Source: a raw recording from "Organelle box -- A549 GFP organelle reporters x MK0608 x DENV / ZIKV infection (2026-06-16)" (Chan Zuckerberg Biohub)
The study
Live human A549 lung adenocarcinoma cells carrying one GFP organelle marker and one mCherry virus reporter are filmed with or without dengue or Zika virus, and with MK-0608, an inhibitor of viral genome replication, or its solvent DMSO. For this marker the conditions are uninfected or dengue-infected, each with DMSO or 30 uM MK-0608.

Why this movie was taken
It is one of 9 fields of the uninfected DMSO control, well A3; fields may overlap and are not independent replicates. Nobody chose it for its content. Top left: GFP-G3BP1, a stress granule marker (maximum projection, perhaps not the cells' whole depth). Top right: label-free phase, one plane. Bottom left: mCherry pAL40, a dengue infection sensor; from general knowledge, such sensors are anchored in the endoplasmic reticulum and enter the nucleus when cut by viral protease. Bottom right: merge, GFP green, mCherry magenta. Spinning-disk confocal, 0.353 µm per pixel, gamma 0.7, fixed contrast; bright parts can saturate. Four frames, at 0, 6, 12 and 18 h after the first; cells can move, divide or detach unseen between them. No correction for bleaching, drift or focus.

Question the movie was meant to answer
Without virus or drug, how are G3BP1 and the sensor distributed in the cells, and does anything change over 18 h?

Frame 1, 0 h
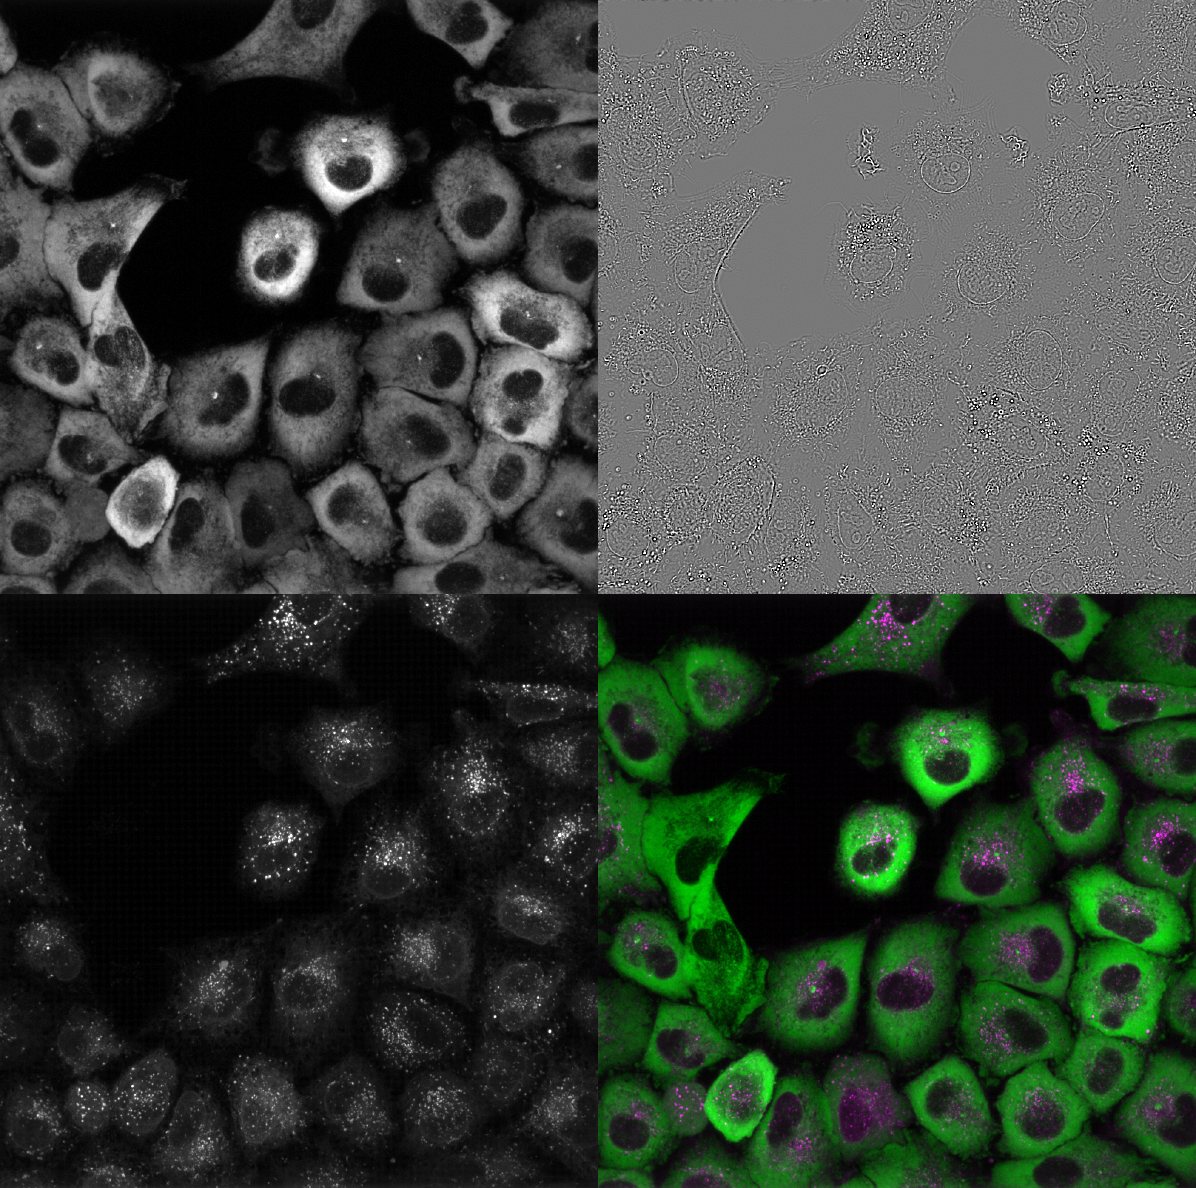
These A549 lung epithelial cells are in a largely unstressed state, with translation probably running normally. G3BP1 is an RNA-binding protein that normally stays dispersed in the cytoplasm. When translation initiation stalls and ribosome-free mRNA accumulates, G3BP1 binds that RNA and condenses with it into stress granules. Here it fills the cytoplasm almost evenly and is excluded from most nuclei. Several cells carry one or a few small foci, often near the nucleus, but none shows the many scattered granules of a full stress response. G3BP1 level varies between cells; the brightest are compact, so both expression and thickness could contribute. In one small rounded cell in the lower sheet G3BP1 is even throughout with no nucleus excluded, so it is probably in mitosis.

The sensor should stay tethered to the ER until dengue protease releases it to the nucleus. Nuclei generally show no enrichment: typically they hold a faint haze close to, or somewhat below, that of the adjacent cytoplasm, and many have a thin rim, as expected for an ER and nuclear envelope pool without protease. One low-G3BP1 cell in the lower sheet is simply sensor-rich: its nucleus is about 0.9 times its own bright surroundings, and its low G3BP1 makes the sensor stand out. The brightest sensor is in puncta clustered beside the nucleus. These are possibly lysosomes, where red fluorescent proteins are known to resist breakdown and accumulate [PMC9385206]. Two cells bordering the gap have almost no sensor, so reporter expression is uneven.

The cells form a spread sheet around open substrate, about a fifth of the field, with two cells isolated inside it. Over 18 h, this control tests whether growth and imaging alone alter either pattern.

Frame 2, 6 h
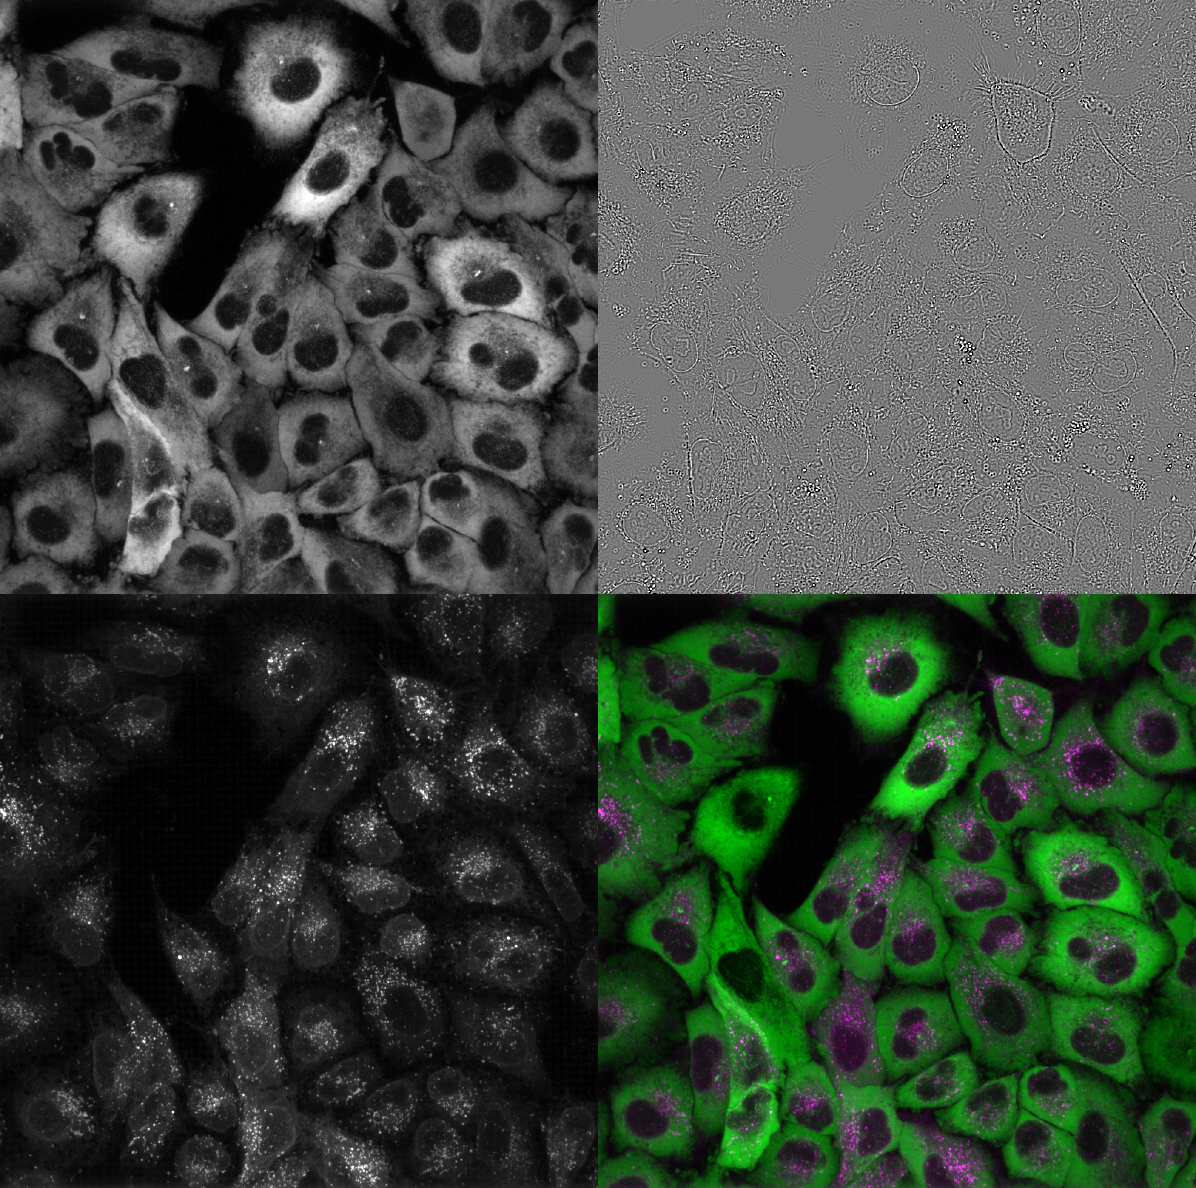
The sheet has crowded in on the open substrate, reducing the main gap to a narrow cleft, and more cells now fill the field, many with smaller footprints. Migration and division probably both contribute, but the 6 h gap hides both, and no cell is plainly in mitosis. The two isolated bright cells are probably the ones now at the cleft: one is broadly spread, while the other has elongated to touch the sheet. To their right, a compact cell trails fine fibres like retraction fibres, so it may be pulling in or near division.

G3BP1 remains diffuse, with only occasional foci near nuclei, so crowding and imaging have not provoked a broad stress granule response. The sensor still clusters in puncta beside the nuclei. Rims around many nuclei suggest an ER and nuclear envelope pool, and some of these outlines are lobed or multiple within one cell. Two sensor-poor cells persist at the cleft, probably the same pair, as would happen if they stably lack expression; another sensor-poor cell is now at the field's edge, away from the cleft. A low-G3BP1, sensor-rich cell, probably the earlier one, now has a clear nuclear rim, and its nucleus is dimmer than its own cytoplasm, about 0.7 times. That fits high expression of an intact, tethered sensor rather than cleavage.

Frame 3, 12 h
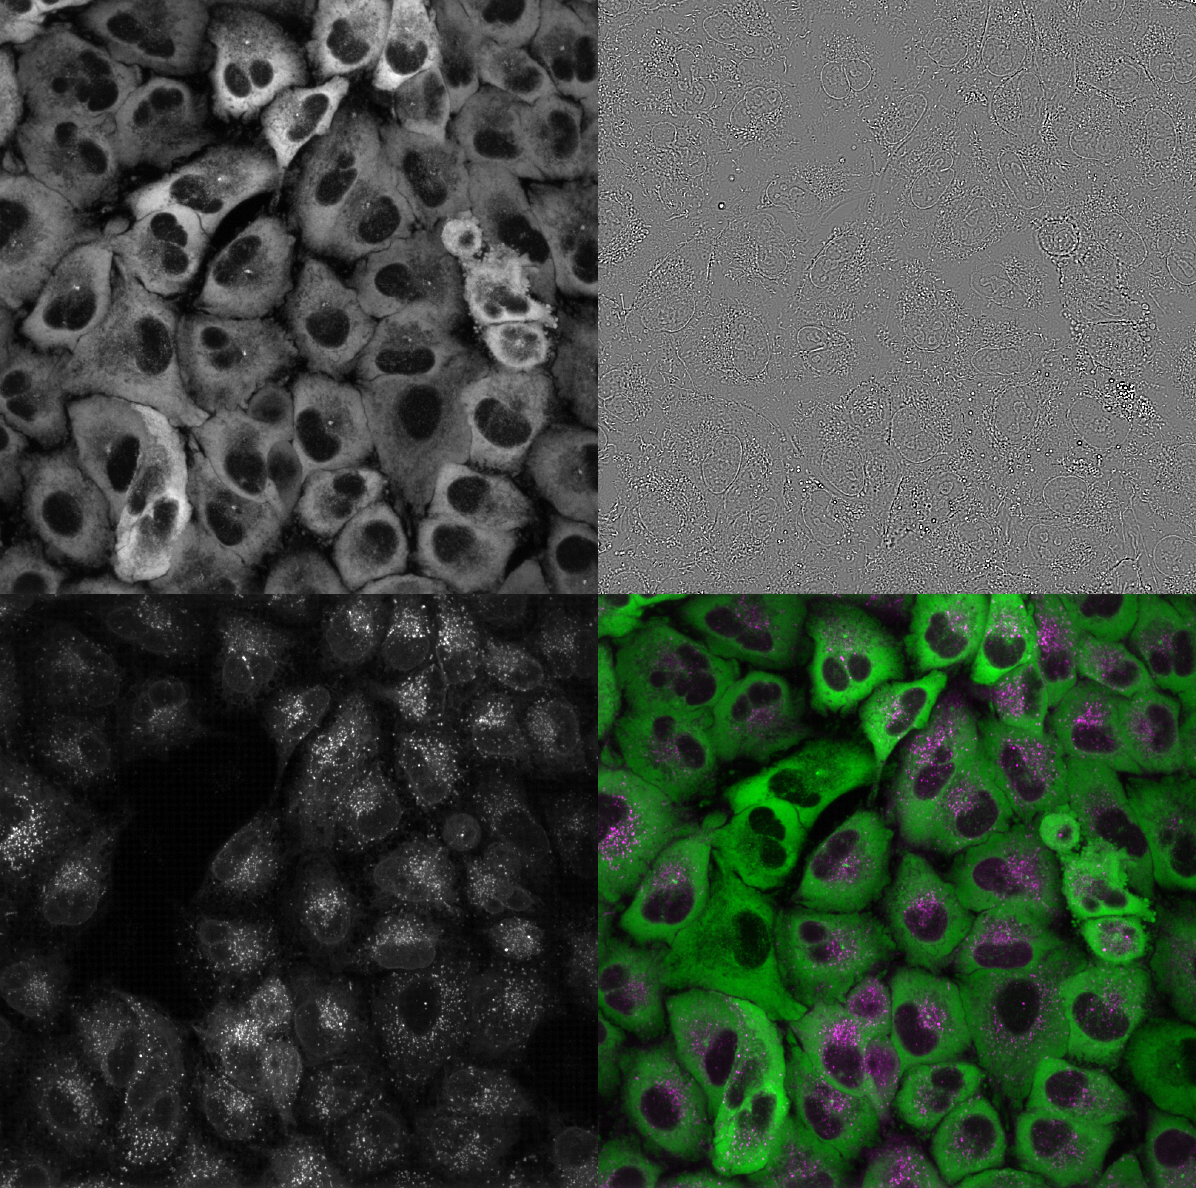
The sheet has nearly sealed, leaving a slit between neighbours. The sensor-free area at the old gap is now mostly occupied by three sensor-poor cells that still contain G3BP1. Since there were two before, the upper one probably divided unseen into the adjoining pair, and heritable lack of expression would explain why both lack sensor.

The low-G3BP1, sensor-rich cell seems to have become two compact cells with the same pattern, probably daughters. G3BP1 is only partly excluded from their nuclei, which may reflect cytoplasm above and below in such small cells. Sensor is high throughout both cells, and their nuclei are still no brighter than their own cytoplasm, about 0.9 times, so a high inherited expression level explains them without cleavage. Elsewhere the sensor remains punctate beside nuclei that show no enrichment.

On the right, two spread, G3BP1-rich cells have given way to a ragged, blebbing cell and a compact one, with a small round body alongside. The ragged cell holds several small, lobed nuclear outlines still rimmed by sensor, and the round body encloses a single small one. They may be daughters rounding out of an unseen, perhaps uneven division, although contraction and death cannot be excluded. G3BP1 otherwise stays diffuse with occasional foci, so closing the sheet has not triggered widespread stress granule assembly.

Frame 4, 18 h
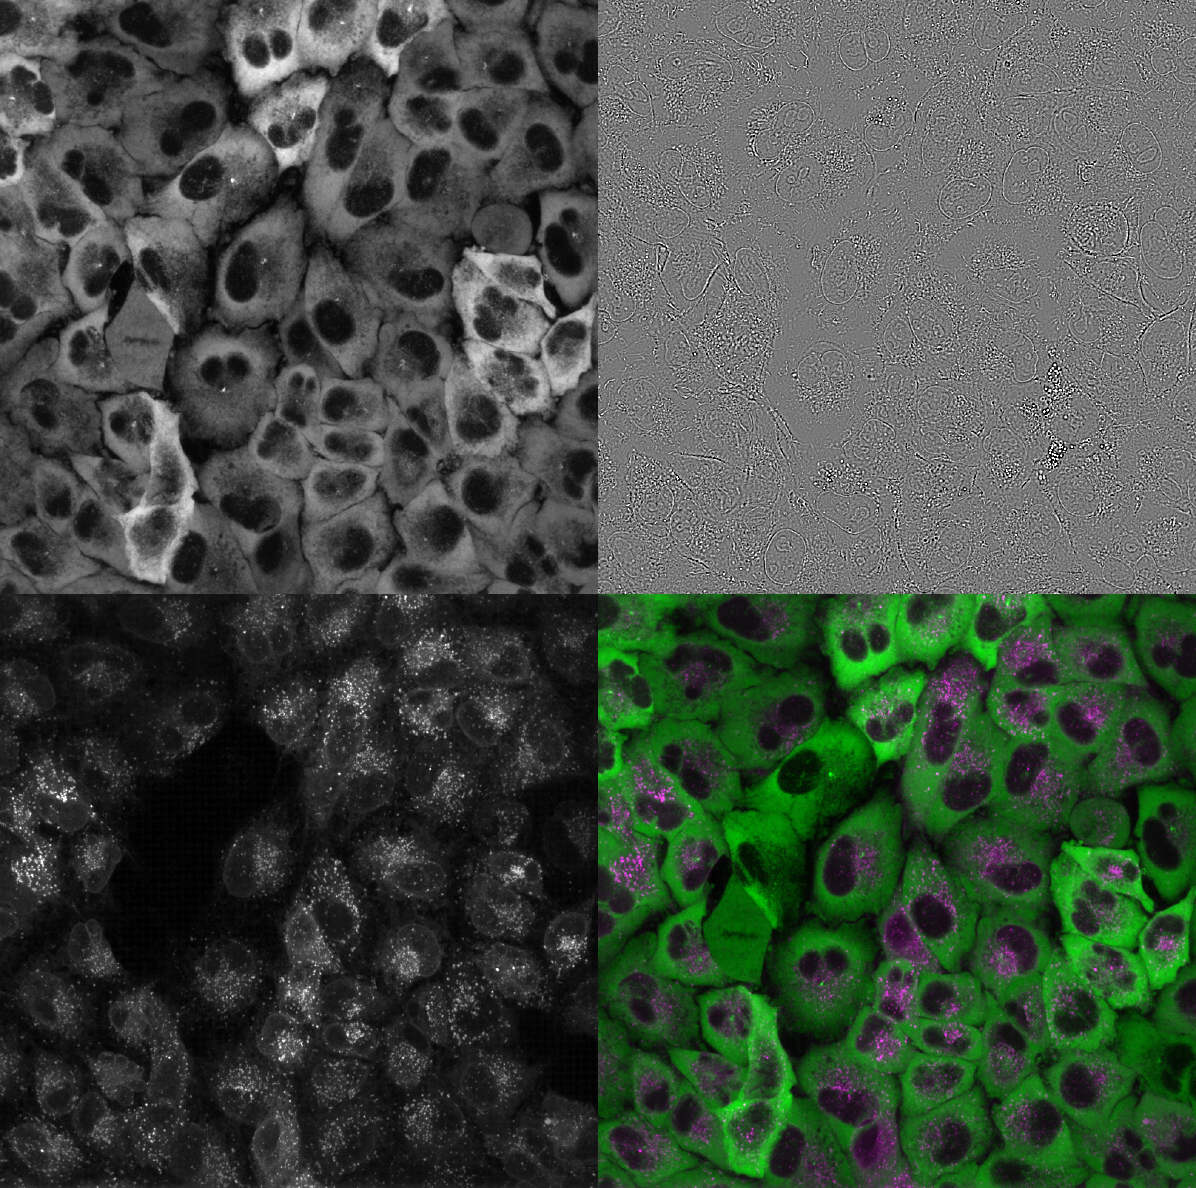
Proliferation is now directly visible. One sensor-poor cell, probably the lowest of the three, is in metaphase: its nuclear envelope has broken down, so G3BP1 fills the cell except for a thin central bar where the aligned chromosomes exclude it. No granules accompany this. On the right, a rounded cell about 20 µm across lacks an excluded nucleus, and its sensor puncta are pushed to one side, so it is probably also mitotic. The growing cluster of small cells in the lower sheet suggests other divisions went unseen.

The ragged, G3BP1-rich group has been replaced by about four similarly bright, spread cells with distinct nuclei. That favours division and respreading over death, though immigration is possible. Several of these nuclei are lobed, as they were at 12 h.

Two low-G3BP1, sensor-rich cells are present about 75 µm apart; they may be the earlier pair moved apart, but identity is uncertain over that distance. Each nucleus has a bright rim and an interior at only about 0.5 to 0.6 times its own cytoplasm, so the sensor in these cells is still held outside the nucleus. Elsewhere the sensor remains in puncta and shows no nuclear enrichment, and G3BP1 stays diffuse with occasional foci. Across 18 h, crowding and division rearranged the sheet but triggered no widespread granule assembly or sensor relocation.

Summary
These A549 cells grow, migrate and divide while G3BP1 stays mostly in its dispersed, unassembled state. G3BP1 is known to condense with ribosome-free mRNA when translation initiation stalls. Its diffuse cytoplasmic pattern therefore suggests, but does not measure, ongoing translation.

At 0 h the cells border an open area of about a fifth of the field. By 6 h the sheet has narrowed the main gap to a cleft, by 12 h to a slit, and at 18 h only small openings remain. Migration and division probably both contribute. A rounded cell at 0 h is probably mitotic; at 18 h one cell is in metaphase and another rounded cell is probably mitotic. The bright, ragged cells seen at 12 h are more likely to have divided or respread than died, because similar spread cells occupy that area at 18 h.

The sensor stays largely in puncta beside the nuclei, over a faint reticular or diffuse pool with many nuclear rims. The puncta are possibly lysosomes, where red fluorescent proteins can accumulate [PMC9385206]; the fainter pool fits an ER-anchored protein. Expression of both reporters varies between cells throughout.

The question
Without virus or drug, G3BP1 is diffuse in the cytoplasm and excluded from most nuclei, with only occasional small foci. The sensor is mainly punctate and perinuclear, and nuclei are typically close to or dimmer than the adjacent cytoplasm. All four frames show this. In a dengue-infected, DMSO-treated field of the same experiment, nuclear sensor typically reaches about ten times the adjacent cytoplasm by 12 h and G3BP1 foci multiply in some cells, so such changes would have been visible here. A related ER-anchored sensor likewise gained no nuclear signal in uninfected cells [PMC9640912]. Crowding changes cell shape and arrangement, but neither pattern shifts across the population. The exceptions are differences in sensor level: a few cells are sensor-rich and a few have almost none.

The movie answers clearly for the population at these four times, but only partly for changes over 18 h. Granules could form and dissolve between frames, cell identities are inferred, and this is one field. Within cells, median G3BP1 signal rises by about a tenth and sensor by about a third. Two other fields of this well rise similarly or more in sensor. Crowded, thicker cells could explain this as well as expression, and uncorrected bleaching could hide part of it.

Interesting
1. Rare low-G3BP1 cells look as if they carry nuclear sensor when the two signals are overlaid: apparently one at 0 and 6 h, and two at 12 and 18 h. They are sensor-rich throughout, and their nuclei are only about 0.5 to 0.9 times their own cytoplasm, so I see no evidence of cleavage. I am fairly sure of this, but unsure of lineage. Scoring infection by the nucleus-to-cytoplasm ratio in each cell, rather than by nuclear brightness, would avoid counting them as false positives; z-stacks and a protease-resistant sensor would test it.

2. Sensor-poor cells at the closing gap go from two to three between 6 and 12 h but keep G3BP1, and one is in metaphase at 18 h. Another sensor-poor cell sits at the field's edge from 6 h. Heritable loss or silencing of the reporter could explain this, and would hide infection in such cells. The lack of signal is clear; the inheritance is probable. Clonal tracking, sorting and transgene PCR would test it.

3. Several cells, from 0 h onward, appear to have two or more nuclei or one deeply lobed nucleus. G3BP1 exclusion and, in many, sensor rims outline the same lobes. Failed cytokinesis or abnormal mitosis is possible. I am moderately sure of the shapes but not of their cause, because projected lobes can still join out of view. DNA and membrane dyes with time-lapse every few minutes would distinguish these.

